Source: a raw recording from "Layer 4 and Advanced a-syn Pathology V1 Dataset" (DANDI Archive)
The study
Alpha-synuclein preformed fibrils, which seed Lewy-like aggregates, were injected into mouse primary visual cortex (V1). Neuronal calcium was then imaged in living mice to follow layer 4 activity 3-6 months after injection and, in another mouse line, activity at an advanced stage of pathology.

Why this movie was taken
It is one recording of many, not chosen for what it shows. It shows V1 of live Scnn1a-Cre:GCaMP8s mouse 1161, 5 months after injection; the file does not say whether this mouse got fibrils or was a control. The run is labelled DG, read as drifting gratings; stimulus times are not stored. Two-photon imaging shows GCaMP8s, targeted mainly to layer 4 excitatory neurons; it brightens when they fire and does not label aggregates. Left: fluorescence. Right: rise above baseline (dF/F, each pixel's 30th percentile in this clip), black 0% to white +60%, in the same field; fine speckle is noise, embossed edges are tissue motion. The excerpt has 150 frames over 59.6 s, 0.4 s apart, each averaging 4 raw frames taken at 10 Hz, so fast events are blurred. Frames were rigidly aligned (shifts up to 3 px) and smoothed; bleaching was not corrected. Scale not recorded; orientation may be rotated or mirrored.

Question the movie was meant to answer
Which labelled cells, if any, change in calcium signal during this run, when, and how are any changes distributed across cells and time?

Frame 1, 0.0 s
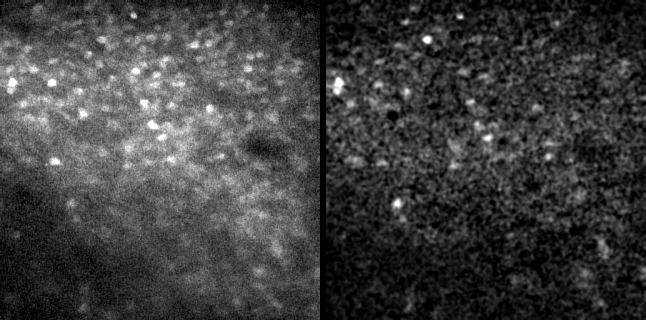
These are probably mostly layer 4 excitatory neurons of mouse V1, the main cortical target of visual input from the thalamus. They receive thalamic drive together with recurrent excitation and local inhibition. When one spikes, voltage-gated channels admit calcium, which GCaMP8s binds and reports as brighter fluorescence; pumps and buffers then clear it. In healthy V1, drifting gratings recruit different cells according to orientation and direction. This run asks how activity is shared across cells and time, in a mouse whose fibril status is unknown.

The population is already sparsely active. A few separate somata stand well above their own baselines, including an adjacent pair at the field's edge, while most labelled cells stay near theirs. Some of the brightest somata in raw fluorescence show only modest rises, so brightness also reflects indicator level, resting calcium and focus. One soma-sized spot sits below baseline, which suggests a cell that is quieter now than for most of the clip, though tissue movement could contribute.

Labelled somata crowd one side and thin out across the other, perhaps because the imaging plane crosses the layer obliquely or expression varies. The small dark gap among them is probably a blood vessel. Without stimulus times, this activity could be visually evoked or spontaneous.

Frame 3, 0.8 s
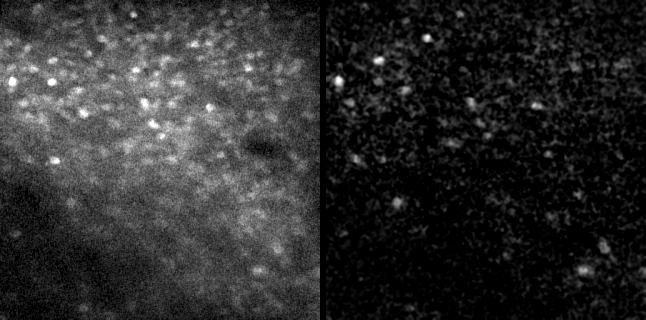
The active set is turning over cell by cell: some neurons are being recruited while others fall quiet. A soma near the active edge pair climbs over both steps to become one of the strongest responders, and another in the sparsely labelled region also rises, so each has probably just fired a burst. Meanwhile the isolated soma below the dense band and one in the band's centre dim over successive frames, as expected when spiking slows and calcium is cleared. One member of the edge pair fades while its neighbour stays high, so the two are not locked together.

Between 0.4 and 0.8 s the diffuse signal between somata also drops toward baseline across the field. Less shared activity in dendrites and axons could do this, but so abrupt and uniform a fall could equally be a focus or illumination change, which would also exaggerate the dimming of somata. The cells that brighten against it are therefore the firmer evidence.

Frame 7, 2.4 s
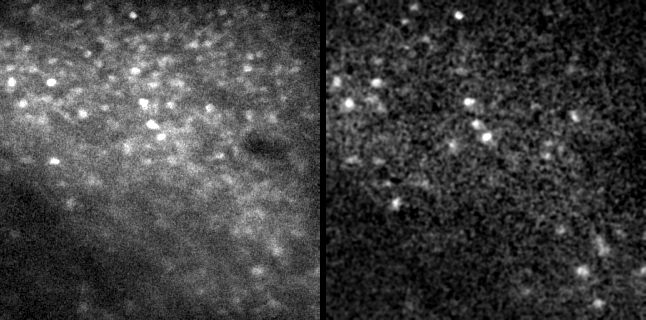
Three neighbouring neurons in the centre of the dense band are being recruited in a staggered sequence. The lowest jumps first, by 1.2 s. The upper one builds to its peak around 2.0 s, and the middle one climbs last, so all three are high at 2.4 s. The first two brightened while the field around them was dimming, which makes real spiking the best explanation. Staying high for about a second probably needs continued firing, since GCaMP8s signals otherwise decay within fractions of a second. Shared thalamic or recurrent input could link the trio, but chance overlap is possible.

Two somata that were active at 0.8 s fade to near baseline, while scattered others, including one near the edge pair and one at the far margin, switch on at 2.4 s.

The diffuse signal falls until 1.6 s, then rebounds fieldwide by 2.0 s, through neuropil activity or a focus or illumination shift. The isolated soma below the band dips and recovers with it, but its contrast against its own surroundings changes by about a third, well beyond the field's swing of about 12%, so it probably slowed and then fired again.

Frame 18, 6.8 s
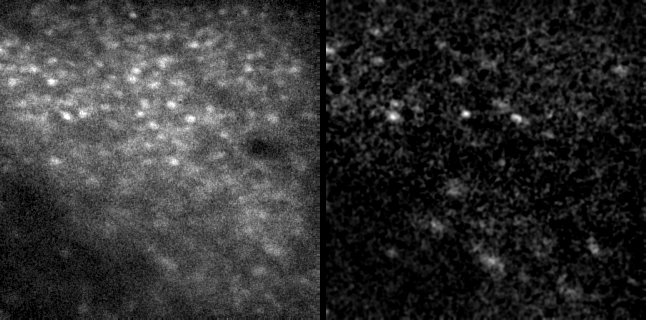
The earlier ensemble is falling silent, and after a lull a different small set of neurons takes over. The central trio decays unevenly: the middle cell, last to be recruited, is near baseline by 4.0 s and the lowest is well down, but the upper one brightens again at 4.0-4.4 s before fading by about 5.2 s, so it probably fires a second time. Edge cells last about as long, one soma at the far margin stays high until about 4.8 s, and a sparse-side soma flashes at 4.4 s, so the population does not switch off in one step.

At 4.8 s the diffuse signal rises across the field with few strong somata, perhaps subthreshold-scale or neuropil activity. The isolated soma below the band stays dim through that rise, which supports a real drop in its firing.

One new cell in the band jumps by 5.6 s and a second by 6.0 s, both against a darkening background; they stay up at 6.8 s, joined by a soma nearer the edge. These are probably genuine bursts. Two soft, elongated patches in the sparse region build from about 4.8 s and hold their places to 6.8 s through both brighter and darker surroundings, so they are probably local activity too, in cells or processes partly out of focus.

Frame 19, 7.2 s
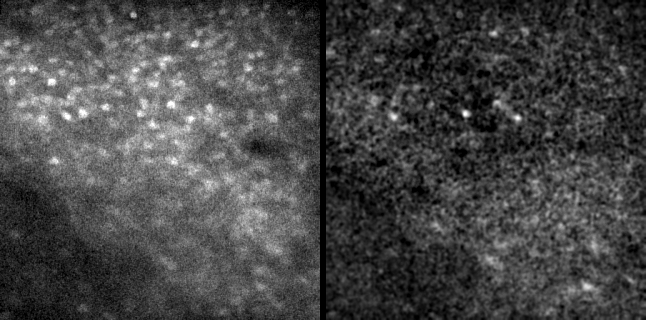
Two neurons in the dense band keep firing while the tissue around them shifts to a higher diffuse signal. They have stayed bright since 5.6-6.0 s, longer than a single brief burst should last with GCaMP8s, so they are probably still spiking. The third member of that set, nearer the edge, has begun to fade, so the ensemble is again breaking up cell by cell. A neighbour of the band pair brightens modestly, and a few other small spots rise, including one in the sparse region.

The largest change is a diffuse rise within 0.4 s. It is about 15% of the fluorescence across the sparse side beyond the vessel and in the dark corner, but only about 5% at the band's outer margin, so it is not a uniform change in light. Synchronous activity in labelled dendrites and axons could produce such a gradient; a slight tilt of the imaging plane cannot be excluded. The soft patches there lose contrast as the rise arrives, so it is not simply those sites firing harder.

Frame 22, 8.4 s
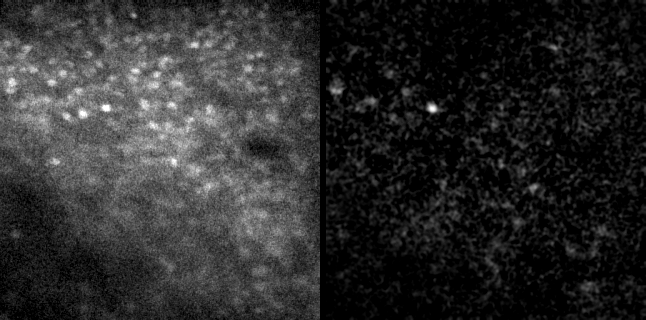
Activity passes to a single dominant neuron as the previous ensemble goes quiet. The sustained band pair fades together: both are well down at 7.6 s and near baseline by 8.4 s. A soma between them and the field's edge, only faintly raised at 7.6 s, then jumps within one step to become the strongest responder and is still high at 8.4 s. Its rise against falling surroundings makes a burst of spikes the best explanation.

Two neighbouring cells at the band's lower margin, toward the sparse region, come up together at 7.6 s. One fades quickly; the other lasts through 8.0 s and weakens by 8.4 s. Meanwhile a site in the edge group brightens again, so neurons there probably fire repeatedly.

The diffuse rise of 7.2 s drains away over successive frames. A wave of neuropil activity subsiding would fit; the vessel gap and the pattern of quiet somata show no clear return of the imaging plane that would explain it.

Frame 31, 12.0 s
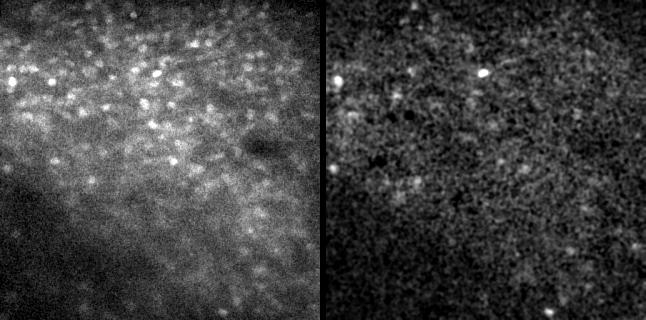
The population passes through a quiet trough and then recruits a broader set of neurons. The dominant cell holds its peak through 8.8 s, steps down at 9.2 s, stays at that lower level to about 10.4 s and nears its surroundings by about 11.6 s. That slow, stepped fall probably reflects tapering spikes rather than one burst. At 9.6 s it is almost the only cell above baseline in a field-wide dip.

The diffuse signal rebounds by 10.4 s and stays up. The edge pair strengthens, and by 10.8 s a cell at the field's margin in the sparse region and a soma at the edge below the pair join in; all are still high at 12.0 s. A cluster in the band's lower centre peaks near 11.2-11.6 s and fades, while a central band soma jumps by 12.0 s to become one of the strongest, probably a burst.

Three somata sit below baseline at 12.0 s against raised surroundings. One is a bright isolated cell just beneath the band, distinct from the dimmer one farther below it that was active in the first seconds. Quiet somata elsewhere keep their pattern, so reduced firing in these three fits better than a shift of focus.

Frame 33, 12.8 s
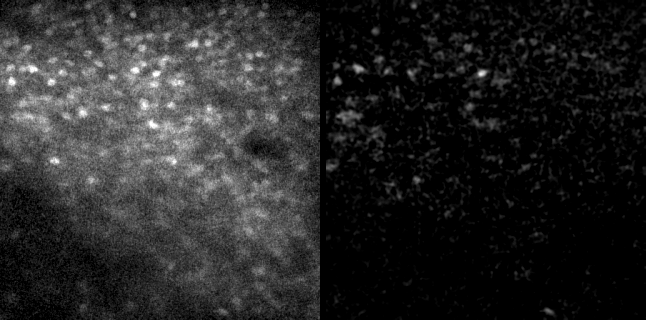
The broad ensemble loses its shared signal within one step, while a few neurons keep their own. Through 12.4 s the central band soma holds its peak, the stronger edge cell and the margin cell in the sparse region stay up, and a band soma between the edge group and the central cell brightens briefly, probably firing a short burst. By 12.8 s fluorescence has dropped by 10-17% everywhere, and most active cells have dimmed with it. The central soma remains clearly raised, so it is probably still spiking or clearing calcium. A neuron beside the edge pair, recruited from 12.0 s, holds its contrast through the fall and is probably still firing.

So even a fall could reflect less activity in dendrites and axons across the field, or less light. Tissue movement is a poorer explanation, because the quiet somata neither shift nor sharpen as the background drops. The bright isolated cell below the band begins to brighten relative to its surroundings, so its earlier low signal probably was reduced firing.

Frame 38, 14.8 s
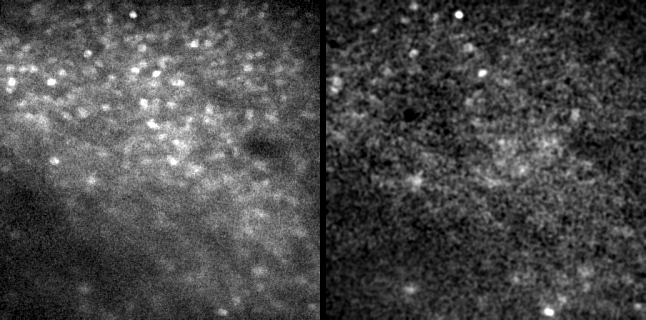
The population first goes quiet and then is re-recruited, with a few neurons leading a broad rise. The central soma decays almost to baseline by 14.0 s, and the cell beside the edge pair fades too, so its firing around 12.8 s was brief. At 14.4 s a soma at the dense band's outer margin jumps from near baseline to one of the strongest signals, before the diffuse rise peaks. A burst of spikes explains this best, and its persistence at 14.8 s suggests continued firing. The margin cell in the sparse region and the central soma climb again, while the edge pair brightens by 14.8 s.

The diffuse signal builds from 14.0 s and is strongest in the band's lower centre near the vessel, so local neuropil activity is plausible. One band soma stands out as a dark spot, but its own contrast has hardly changed since 13.2 s while its surroundings rose, so it is probably just staying quiet. The central and margin cells were also high during the 12.0 s rise, so they may share network drive.

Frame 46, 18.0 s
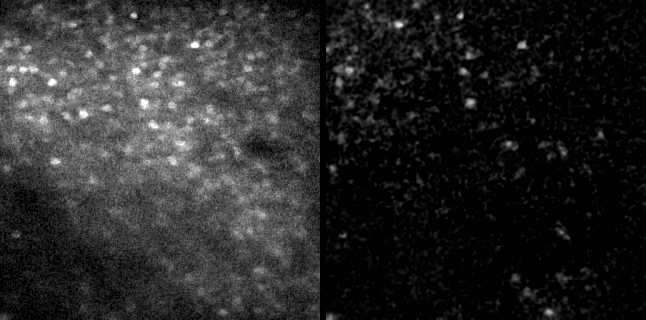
The active set turns over again, as a relay of brief single-cell activations rather than one shared burst. The central soma fades by 15.2-16.0 s. The outer-margin soma weakens by 16.0 s but brightens again at 17.2 s, so it probably fires a second time, while the sparse-side margin cell is strong until about 16.0 s and then declines. One edge-pair cell peaks around 16.0-16.8 s, and the edge soma below it is strong by 16.8 s. Also at 16.8 s, a soma in the outer band and one in the band's lower centre brighten, the latter only briefly. A central-band neighbour of the earlier responders is up by 17.6 s. These staggered, cell-sized rises against a flat or falling background are probably bursts.

By 18.0 s the diffuse signal has collapsed, except partly in the band near the edge group, so the loss is not a uniform light change. Reduced neuropil activity, lingering longest there, could explain it. The band soma that looked dark at 14.8 s has brightened since about 16.8 s without any general change in the quiet somata around it, so it has probably resumed firing.

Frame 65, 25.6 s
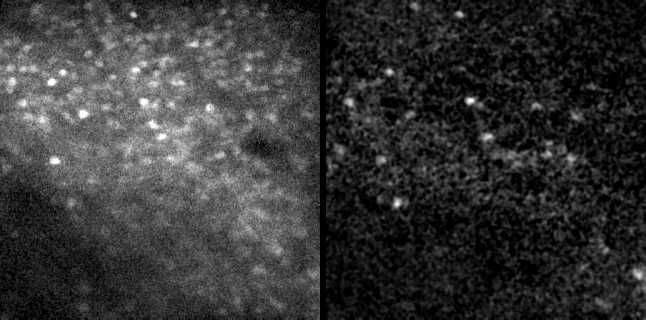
Activity keeps moving between small groups of neurons, with a near-silent gap in the middle. At 19.2 s an edge-group soma is strongest. By 20.4 s it has faded, and a band soma on the vessel side leads instead, with two neighbours nearer the edge group and one outer-band cell also up; these are probably bursts. At 21.6 s somata and diffuse signal have all sunk close to baseline. The simultaneous fall could be a network lull or a light change, so it cannot be read as silencing of each cell.

Recovery begins with individual cells. At 22.0 s the outer-margin soma becomes strongest and a soma near the edge group joins it; the outer-margin cell stays high to 23.2 s although the field darkens again at 22.8 s, which favours spiking. The bright isolated soma just below the band and a close central pair stand out with it by 23.2 s. So that isolated cell can respond, and its earlier low signal was not a lasting failure to fire. A new edge-side soma dominates at 24.4-24.8 s and weakens by 25.6 s, when one central cell strengthens and others join as diffuse signal returns, including one in the sparse region and the other isolated cell farther below the band.

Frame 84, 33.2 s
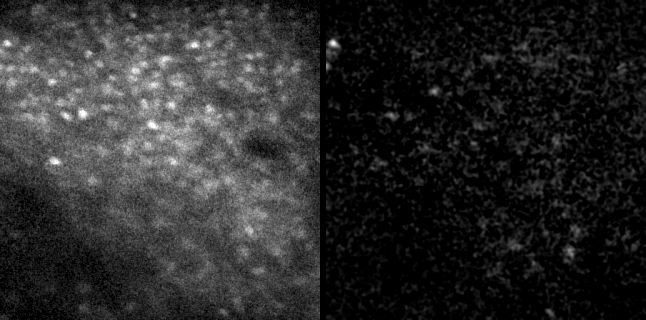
Activity passes from the central neuron to other cells in a staggered hand-off, with one of the clip's broadest recruitments on the way, and by 33.2 s most of the field is near baseline. The central soma stays high through 28.0 s, when an edge soma and one in the outer band, toward the vessel side, join it. At 28.8-29.2 s about a dozen somata are strong at once: the outer-band cell, a second outer-band cell and a soma near the edge group are the brightest, each against its own surroundings, so these are probably bursts. By 29.6 s the central soma has faded, and a soma at the field's edge, above the edge group, has switched on to become the strongest. It stays raised to 33.2 s across a dip, a rebound and a second fall in diffuse signal, so repeated spiking is likely. A sparse-side soma is up for much of 26.8 to 32.0 s, with a dip near 30.4 s.

At 28.0 s the diffuse rise is concentrated in the band's lower centre, as at 14.8 s, which strengthens the case for local neuropil activity. By 29.6 s it is widespread. The bright isolated soma fades after 28.0 s and recovers by 33.2 s without following the diffuse swings, so its own firing probably changed.

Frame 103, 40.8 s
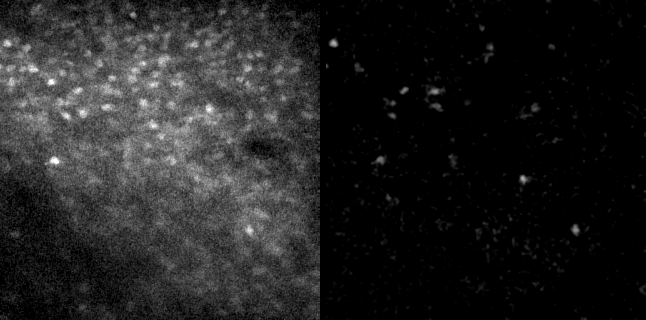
A local group of neurons near the edge group is recruited, then activity disperses to other cells. By 34.0-34.4 s three neighbouring somata in the dense band are raised together. The lowest stays strongest through 36.8 s, while the other two weaken by 35.6 s and a different neighbour just above is up at 36.8 s. Repeated spiking in the lowest cell is likely; shared input could link the group.

The bright isolated soma below the band jumps by 35.6 s, sags a little around 36.8 s and stays high to 38.4 s, so its firing is probably sustained for about 3 s with a brief slackening. It was near baseline at 33.2 s. The edge soma weakens from 36.4 s and brightens again at 40.0 s.

An outer-band soma, up by 37.6 s, is strongest at 38.8 s, when a lower-band cell joins it as the diffuse signal begins to rise; another band cell follows by 39.6 s. By 40.8 s the diffuse signal has collapsed below baseline, leaving scattered cells, including two on the sparse side. Their outlines are ragged, as expected when weak signals barely clear baseline; the field itself has not shifted, so these are probably fading responses.

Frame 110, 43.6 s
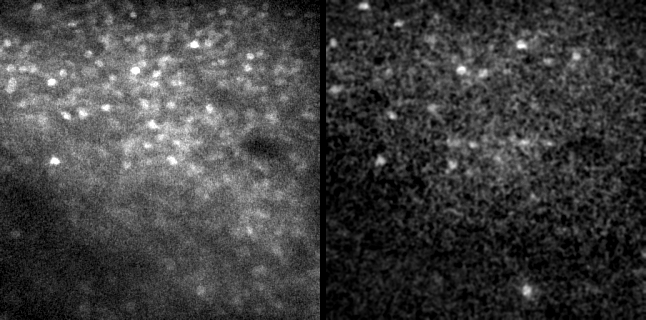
The active set is replaced again, first by a few separate neurons and then by a near-synchronous group in the upper band. Most of the scattered cells of 40.8 s fade by 41.6 s. The bright isolated soma below the band strengthens at 41.2 s, while the diffuse signal is still low, and stays raised to 43.6 s, so it is probably firing again. A band soma near it follows by 42.4 s.

At 42.8 s, one neuron deep in the sparse region switches on, as does another in the band. The sparse-side cell holds through the diffuse dip at 43.2 s, which favours sustained spiking. By 43.6 s several upper-band somata have jumped within one step, the strongest well above the concurrent diffuse rise. Shared thalamic or recurrent drive could recruit them together.

Lower-band cells also brighten from 42.4 s, and by 43.2 s they form a straight row of stretched spots. One is well shaped and occupies the same place as a soma active near 29.6-30.4 s, so it is probably firing. The row stays put for over a second, which motion alone explains poorly, but its alignment with the scan direction is a warning against counting every spot as a cell.

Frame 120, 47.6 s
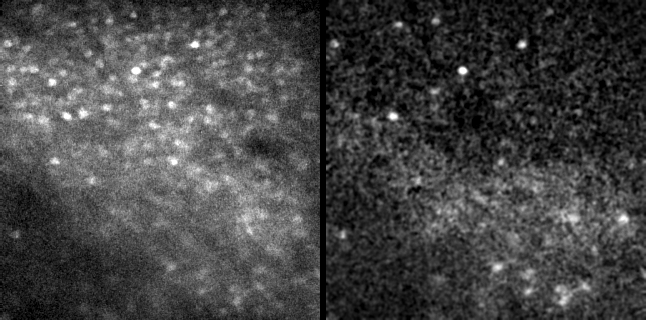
Two upper-band neurons outlast the group recruited with them, staying active for about 4 s while activity begins to shift toward the sparse side. At 44.0 s a close neighbour of one of them jumps to match the strongest cells, and a soma nearer the edge group is up by 44.4 s. All four stand out at 44.8 s as the diffuse signal collapses, which favours real spiking. The neighbour and the edge-side soma then fade by 46.4 s. Of the two persistent cells, one stays very bright throughout; the other weakens at 46.8-47.2 s and partly recovers, although the 47.2 s frame is slightly blurred. Holding so long probably needs repeated spiking. The bright isolated soma below the band is already near baseline by 44.4 s.

A sparse-side margin cell joins by 46.0 s and stays up. A band soma near the edge group builds over 46.8-47.6 s to become strong. At 47.6 s diffuse signal rises across the sparse side while the upper band stays dark, which excludes a uniform light change. Several sparse-side somata are up with it, but they came on at different times between 45.6 and 47.6 s, while one there was fading, so local spiking and neuropil activity fit better than a single tilt of the plane.

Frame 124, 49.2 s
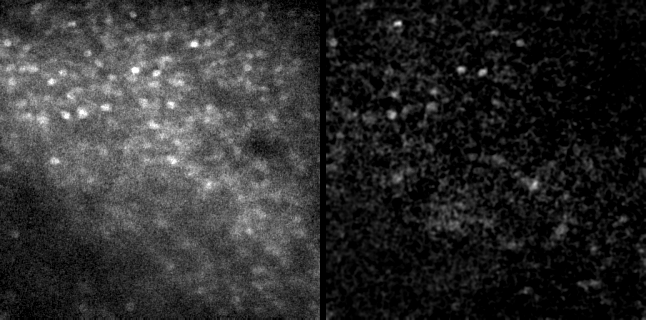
Firing broadens from one persistent upper-band neuron to its close neighbour, then both wind down as the wider signal collapses. The neighbour switches on at 48.0 s and by 48.4-48.8 s matches or exceeds the older responder, which is still very bright and falls clearly only at 49.2 s. A jump in one of two adjacent cells is hard to explain by a focus shift, so the neighbour probably fired a new burst.

Another soma, at the band's lower margin, jumps at 48.0 s and stays high through 48.8 s although its surroundings darken, which also favours spiking. Several cells in and near the edge group come up modestly at 48.8 s, and a soma at the field's upper edge is among the strongest left at 49.2 s.

The diffuse signal evens out across the field by 48.0 s, its highest level of the run so far, then falls sharply from 48.8 s, most deeply on the vessel side. The sparse-side somata decline over 48.0-49.2 s at different rates, one lasting little beyond 48.0 s and another peaking there, so separate decays of activity fit, with a neuropil lull adding to the loss.

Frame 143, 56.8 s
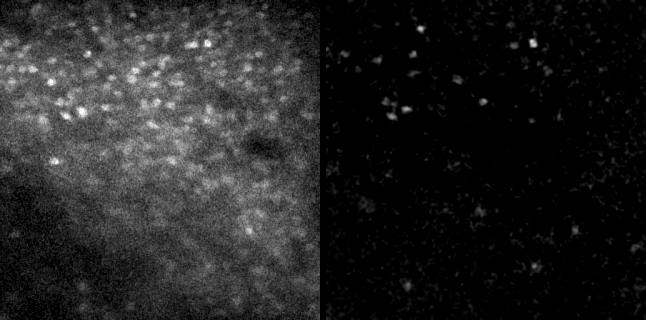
A few neurons keep firing through repeated rises and falls in the shared signal, then a local group in the band takes over. The previously active upper-band neighbours weaken from 49.2 s and are faint by 50.8 s. A sparse-side margin cell, up from 49.6 s, stands out against the 50.4 s dip and, joined by a close neighbour by 52.4 s, stays raised past 54.4 s. An upper-band soma is up from about 51.2 s and still faintly raised at 56.8 s. Their persistence through dips at 50.4 and 52.8 s favours repeated spiking. The bright isolated cell brightens modestly at 53.2-54.0 s, then goes quiet.

Three neighbouring somata above the isolated cell build from 54.4 s and are strong together at 54.8-55.6 s, after the wider signal has dropped at 54.8 s, so shared input probably contributes to their firing. At 56.4 s two upper-band somata and a central one jump together as the diffuse signal peaks; when it collapses at 56.8 s one of the upper-band cells is left as the strongest, probably with a burst, and two of the trio are still raised. The isolated cell stays near baseline. The recurring diffuse swings are probably at least partly neuropil activity.

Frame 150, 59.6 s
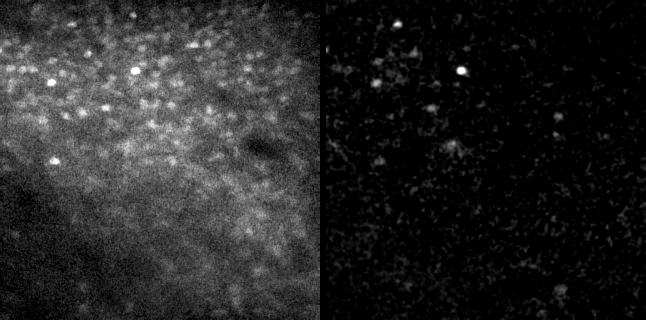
Firing passes from the local trio to a new, staggered set of neurons and ends concentrated in one central cell. The trio and the upper-band soma that led at 56.8 s fade by 57.6-58.4 s, while the isolated cell rises modestly around 57.6 s. As the diffuse signal climbs at 58.4 s, an edge-group soma, a band soma and one near the vessel exceed it. The first two stay strong at 58.8 s as that rise drains, which favours spiking. The central soma then jumps at 59.2 s and climbs further by 59.6 s against darkening surroundings, and an upper-edge soma switches on in the last step; both are probably new bursts.

A hazy patch in the band's lower centre outlasts the wider rise, supporting local neuropil activity there, although an out-of-focus cell is possible.

Across the run, activity is sparse, recurrent and mostly staggered, with small local groups. Without stimulus times or fibril status, neither visual tuning nor pathology can be inferred.

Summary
The labelled cells, probably mostly layer 4 excitatory neurons, combine thalamic and recurrent excitation with local inhibition. Spiking admits calcium, which GCaMP8s reports as brightening. Throughout the minute, a few neurons were active at a time and the active set kept changing. A central trio came on one after another by 2.4 s, a band pair fired from 5.6 to 7.2 s, and one neuron dominated from about 8.0 s before fading by about 11.6 s. Broader recruitment followed around 12.0 s, then staggered activity around 14.4-18.0 s and a near-silent gap at 21.6 s. About a dozen cells were strong together at 28.8-29.2 s. Later, small groups came up near the edge group (34.4 s), in the upper band (43.6 s) and above the isolated cell (54.8-55.6 s). The run ended with one strong central neuron (59.2-59.6 s). Many cells stayed raised for seconds, which probably needs repeated spiking. Diffuse signal also swung repeatedly by about 12% either way. Quiet somata kept nearly the same pattern whether it was high or low, so plane movement is unlikely to be the main cause; neuropil activity probably contributes, and light changes cannot be fully excluded.

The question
The movie answers this partly. Individual neurons clearly changed: the trio at 1.2-2.4 s, the dominant cell at 8.0-8.8 s, the outer-margin soma at 14.4 s and again at 22.0-23.2 s, the sparse-side cell at 42.8-43.6 s and the central soma at 59.2-59.6 s stood out from their own surroundings. Strong responders were scattered, most of them in the dense band where labelled cells crowd, with occasional small local groups. Usually about five somata were strong at once and never more than about fifteen, so there was no all-cell burst. The shared signal has a weak 4 s rhythm, tending to fall within a second after each 4 s mark. In this clip alone it is not convincing, but three of four other grating runs show a 4 s component too, and the one spontaneous run checked does not, so it may follow the stimulus cycle. Field-wide shifts, such as 7.2, 12.8 and 47.6 s, cannot be assigned to single neurons, and not every spot in the row at 43.6 s need be a cell. Visual tuning and any effect of fibrils remain unanswered.

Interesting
1. Some neurons seem to be re-recruited together. The central soma that ends the run was also strong from 43.6 s and modestly raised at 18.0 s, and an upper-edge soma was raised each time. Across the clip their signals correlate at about 0.7, against at most 0.4 when one is shifted in time; most of this comes from the 43.6-49 s episode. They may share a preferred stimulus or belong to a recurrent ensemble. I am fairly sure of the recurrence. Traces aligned to grating times, compared with grey-screen activity, would test it.

2. Close neighbours were partly independent. One of an adjacent upper-band pair faded by 46.4 s and jumped again at 48.0 s while the other stayed very bright throughout. Different tuning could explain this; local inhibition is a guess. Faster imaging with single-cell optogenetic stimulation could test it.

3. Diffuse signal in the band's lower centre rose locally at 14.8 and 28.0 s and outlasted a wider rise at 59.6 s. It may be a patch of active dendrites and axons: in layer 2/3 of mouse V1, neuropil responds to gratings more reliably than neighbouring somata do (PMC5519560). I am unsure here, because out-of-focus cells could mimic it. Multi-plane imaging with an activity-independent red reference would separate these.

